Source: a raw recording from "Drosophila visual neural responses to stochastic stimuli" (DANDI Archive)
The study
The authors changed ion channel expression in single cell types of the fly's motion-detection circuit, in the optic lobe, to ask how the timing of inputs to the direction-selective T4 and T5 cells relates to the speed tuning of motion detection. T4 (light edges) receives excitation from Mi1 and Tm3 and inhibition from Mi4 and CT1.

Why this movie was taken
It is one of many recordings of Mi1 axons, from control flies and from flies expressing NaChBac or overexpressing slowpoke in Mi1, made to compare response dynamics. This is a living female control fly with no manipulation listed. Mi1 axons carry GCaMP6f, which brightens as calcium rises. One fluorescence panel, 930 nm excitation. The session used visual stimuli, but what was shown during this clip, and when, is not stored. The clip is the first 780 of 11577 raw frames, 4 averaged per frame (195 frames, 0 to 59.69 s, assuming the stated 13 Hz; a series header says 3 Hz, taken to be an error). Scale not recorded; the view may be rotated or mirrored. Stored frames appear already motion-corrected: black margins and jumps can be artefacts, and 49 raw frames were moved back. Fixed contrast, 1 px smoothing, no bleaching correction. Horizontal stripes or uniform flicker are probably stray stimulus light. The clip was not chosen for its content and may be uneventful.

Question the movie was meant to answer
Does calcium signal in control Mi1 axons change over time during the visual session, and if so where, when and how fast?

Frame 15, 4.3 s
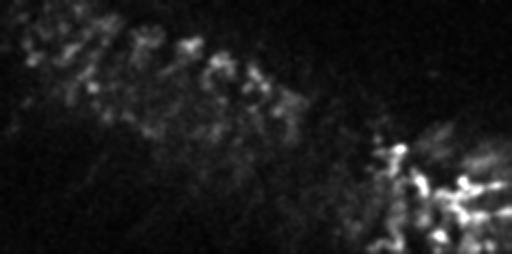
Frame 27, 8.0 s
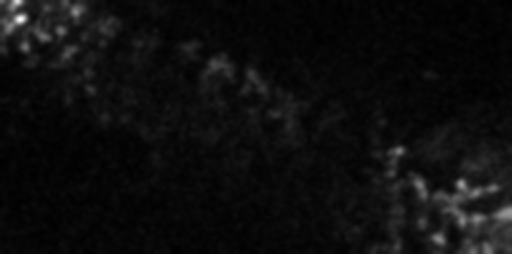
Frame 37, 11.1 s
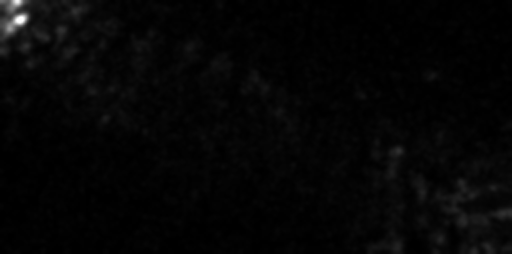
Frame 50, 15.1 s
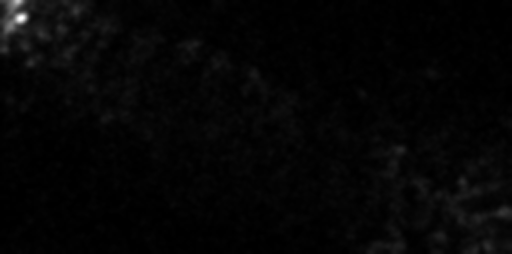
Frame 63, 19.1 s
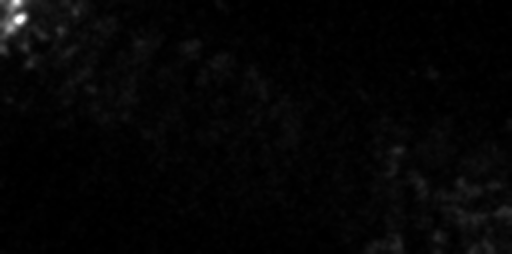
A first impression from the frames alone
Two calcium peaks per flash, with the second at different times in different columns and of varying size. Seen: the kymograph through the thick process shows two peaks in most of the 2 s flashes, with a clear dip between them. At 20.3 and 21.8 s the second is at least as strong as the first. The uppermost bead and fourth terminal tend to recover earlier than the thick process, and the slanted process joins in some flashes but not others. Indicator decay and passive clearance cannot make a second rise. Inference: an early common ON drive is followed by a delayed local drive, from structure in the stimulus, release from feedback inhibition, or a lateral input. If it is circuit-generated, Mi1 output has a late phase that simple transient-filter models of T4 input leave out.

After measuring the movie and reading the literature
Some fly visual columns brighten twice per flash
In one fly, some columns of motion-circuit input neurons brightened, dimmed and brightened again within single two-second flashes, at places and times that mostly changed from flash to flash; the cause is unknown because what the fly was shown was not stored.

The tests that would settle this cannot be run: there is no stimulus record, eye tracking, calcium-insensitive channel or raw 13 Hz data, and none of five other movies has the same flashes. What follows is one fly and seven flashes.

Mi1 neurons carry light-increment signals to T4. Stray light in a tissue-free corner times the stimulus: about 2 s of light in every 4 s, with no second onset inside a flash. Most structures outside the top-left brighten at onset. Then columns diverge. The thick process dips and rises again in 7 of 7 flashes by 10-38% of its first peak. The fourth terminal does so in 5 of 7, usually sooner, the bead in 4 of 7, the second terminal clearly in 2 of 7, and a neighbouring branch in only 1 of 7. A second peak equal to the first occurs once, marginally.

To avoid choosing regions by their second peak, I picked 61 from the first peak alone. A rise of at least 10% appears in 129 of 427 region-flashes; 71 survive limits on image shift and on the change a 1 px error could make. So the effect is real in a minority, not a rule for Mi1.

Artefact was taken seriously. Split halves agree, so it is not pixel noise. Movement is a real worry: only 3 of the 7 process rises have shifts below 1.5 px, a 2 px error could account for five of its rises in size, and terminal 4's variability follows vertical shift. Against this, a shift-tolerant measure keeps the two peaks, and in flash 1 the process nearly doubles while four of four neighbours fall. In flashes 5 and 7 some neighbours rise too. Small focus changes remain possible. Four-frame averaging blurs timing to about 0.3 s and could alias fast flicker; it is unlikely to create slow local rises spanning several frames. The excerpt limits us to seven flashes.

The late pattern repeats between flashes more than chance (r 0.23 without the process and edges), but other flashes predict only 9% of its variance, correcting my earlier 37%. That argues against both an identical structured stimulus and a fixed circuit rebound as the main source. Variable drive, from retinal movement, state or a changing stimulus, fits better but is untested. Top-left beads bright in darkness show the field is not uniformly driven.

The nearest paper opened, PMC13211874, reports averaged Mi1 flash responses as transient plus plateau. Averaging could hide variable second peaks; that is inference. The source paper was unreadable. Worth checking against the stimulus file; not evidence for a new phase of Mi1 output.

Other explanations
1. Spatially structured or moving stimulus inside the flash, about 30%. For: column-shaped patches, above-chance repeat. Against: an identical repeated stimulus should give far more than 9% held-out variance; the bead is absent in flashes 1, 4, 7.
2. Retinal movement shifting columns across contrast on the screen, about 25%. For: flash-to-flash change; PMC10103069. Against: process second peak at 1.5-1.9 s in 7 of 7; no eye data; needs spatial contrast on the screen.
3. Circuit-generated late phase (feedback, lateral input, state), about 25%. For: local; consistent process timing. Against: low repeatability elsewhere; averaged Mi1 flash responses in PMC13211874 are transient plus plateau.
4. Movement or focus artefact as the main cause, about 15%. For: shifts up to 5-6 px; terminal 4's late deviations correlate -0.76 with vertical shift; process is within about 2-20 px of the frame edge and a 2 px error alone could change its mean from 0.71 to 1.15, enough for 5 of its 7 rises (a check against); 58 of 129 blind rises fail the strict test. Against: 71 blind rises pass; a shift-tolerant brightest-patch measure keeps the process's two peaks (7 of 7, smallest 3% above dip-adjacent frames in sequence, all visible in the traces of); spatial late change does not follow motion overall (r 0.11); neighbours fall in flash 1.
5. Noise, saturation, stray light, indicator decay, below 5%: split halves agree; stray light adds about 6 counts without a dip; decay cannot rise.

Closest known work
PMC13211874 (opened) is nearest: GCaMP6f in Mi1 axon terminals, full-field flashes (5 s). Same: cell, sensor, ON transient then plateau; C2 feedback shapes the response. Differs: average of 24 cells in 5 flies, and no second peak or flash-to-flash column variation in the passages read. What would be new here is only that late rise, in one fly, cause unknown.
PMC10103069 (opened): retinal saccades shift receptive fields and activate visual neurons. Differs: no Mi1, no flashes.
PMC8967382 (opened): L1 transient plus sustained parts; no second peak in passages read.
PMC7485980 (opened): L2 secondary response to flashes, of opposite sign, upstream cell.
PMC8371135 (opened): octopamine agonist changes Tm9 flash responses.
PMC5435463: search result only, not opened.

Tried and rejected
Sideways motion as the sole cause: not supported, since 71 of 427 blind region-flashes pass the strict test and a control shift was recovered correctly, but it cannot be excluded for individual rises in flashes 4-6. Saturation as cause of the dip: rejected. Second mean-luminance onset: not seen. Pure randomness between flashes: rejected. A fixed column pattern: rejected as the main part (9% held-out variance). The 37% in-sample figure and an r of 0.49 inflated by static differences were set aside. In flashes 1-3 alone the repeat is only just above the 99% null (0.36 against 0.34). Blur from averaging displaced frames: no consistent loss of sharpness at dips. The first registration call failed and was redone.

